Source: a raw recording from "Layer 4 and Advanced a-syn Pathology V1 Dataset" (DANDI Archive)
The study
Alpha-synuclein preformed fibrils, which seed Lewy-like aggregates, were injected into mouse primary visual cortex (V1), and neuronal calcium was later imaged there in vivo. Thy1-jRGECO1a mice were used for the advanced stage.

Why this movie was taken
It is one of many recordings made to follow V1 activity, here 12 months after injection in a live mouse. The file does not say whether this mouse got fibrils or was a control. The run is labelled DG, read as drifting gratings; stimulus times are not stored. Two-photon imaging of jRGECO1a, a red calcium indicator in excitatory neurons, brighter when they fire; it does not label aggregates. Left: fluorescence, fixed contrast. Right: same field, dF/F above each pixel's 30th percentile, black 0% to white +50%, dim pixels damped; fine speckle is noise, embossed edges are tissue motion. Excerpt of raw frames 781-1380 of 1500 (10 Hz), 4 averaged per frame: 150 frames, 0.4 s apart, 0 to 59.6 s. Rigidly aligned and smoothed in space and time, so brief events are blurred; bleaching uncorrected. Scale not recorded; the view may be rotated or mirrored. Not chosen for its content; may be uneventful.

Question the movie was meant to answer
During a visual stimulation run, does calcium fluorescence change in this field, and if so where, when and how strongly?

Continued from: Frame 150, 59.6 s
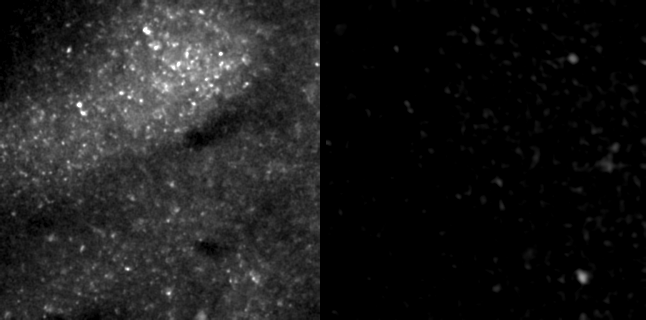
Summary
In this V1 field, excitatory neurons take up calcium when they fire, and jRGECO1a brightens, then decays as calcium is cleared. Over a minute, small sets of cells and neurites become active, give way to others, and in several cases return. A ring-shaped soma and its neighbour in the bright territory fire at 6-8 s and again at 27-31 s. Sites in the dimmer tissue dominate at 13-27 s, led by a structure just beyond the smaller gap that stays raised for about 14 s; it returns with its companion at the tissue margin at 50-56 s. Another pair of somata peaks at 33.6 s, and scattered rounds follow at 36-49 s. A field-wide signal also rises and falls, from about 9% below its usual level (near 32 and 51 s) to 13-14% above (30.4, 41.2 and 56.4 s). It is probably mostly neuropil calcium, because the bright puncta keep their brightness, position and sharpness through most of these swings, as they should not under a brightness or depth change. Real tissue movement is limited mainly to about 5-8, 50-51 and 55-60 s.

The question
The movie answers this partly. Calcium fluorescence does change: compact sites rise roughly 20-75% dF/F, scattered over the whole field, against a diffuse signal that swings by about ±10%. The firmest evidence is local change that opposes or outlasts the background: the structure beyond the smaller gap at 13-27 s, the staggered soma and neighbour at 28-30.8 s, the pair at 33.6 s, whose surrounding puncta do not change, and local recovery at 40.0-40.4 s. Rises at 56-57 s and at the territory's margin at 59 s are less certain because the tissue moved. The diffuse signal tends to recur about every 4 s. Most other grating recordings compared from this study have their strongest rhythm near 4 s, and one spontaneous recording does not, so a repeating stimulus could pace it. This is suggestive only: without stimulus times, visual responses cannot be separated from spontaneous firing, and without group identity or aggregate labelling, no pathology effect can be inferred.

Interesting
First, sets of cells seem to recur: sites active at 6-13 s return at 27-31 s, and two sites active together at 13-27 s return at 50-56 s, while neighbours within a set peak at different times. Neighbouring mouse V1 neurons often prefer different orientations (PMC5078743), so repeated gratings could produce this, as could spontaneous ensembles. I am fairly confident of the staggering, less of the recurrence, not of the cause. Aligning many trials to stimulus times would test tuning.

Second, the structure beyond the smaller gap stays raised for about 14 s although jRGECO1a halves within a few tenths of a second in V1 (PMC6181368, PMC4846379), so its neuron probably fires repeatedly. Raised cortical activity has been reported months after fibril seeding (PMC8643497), but a control neuron could do the same. Simultaneous electrophysiology, with aggregate staining in fibril and control mice, would help.

Third, most bright puncta ignore the field-wide signal. jRGECO1a is known to collect in lysosomes, where it responds less (PMC4846379), and lipofuscin is another candidate; I am fairly sure they are mostly inactive, unsure of their identity. Spectral imaging in unlabelled littermates and lysosomal staining would distinguish these. Neuropil in V1 is coherent over at least 200 micrometres and responds reliably to gratings (PMC5519560), which suits the shared signal here; the ring neuron follows it more closely than the other measured sites.

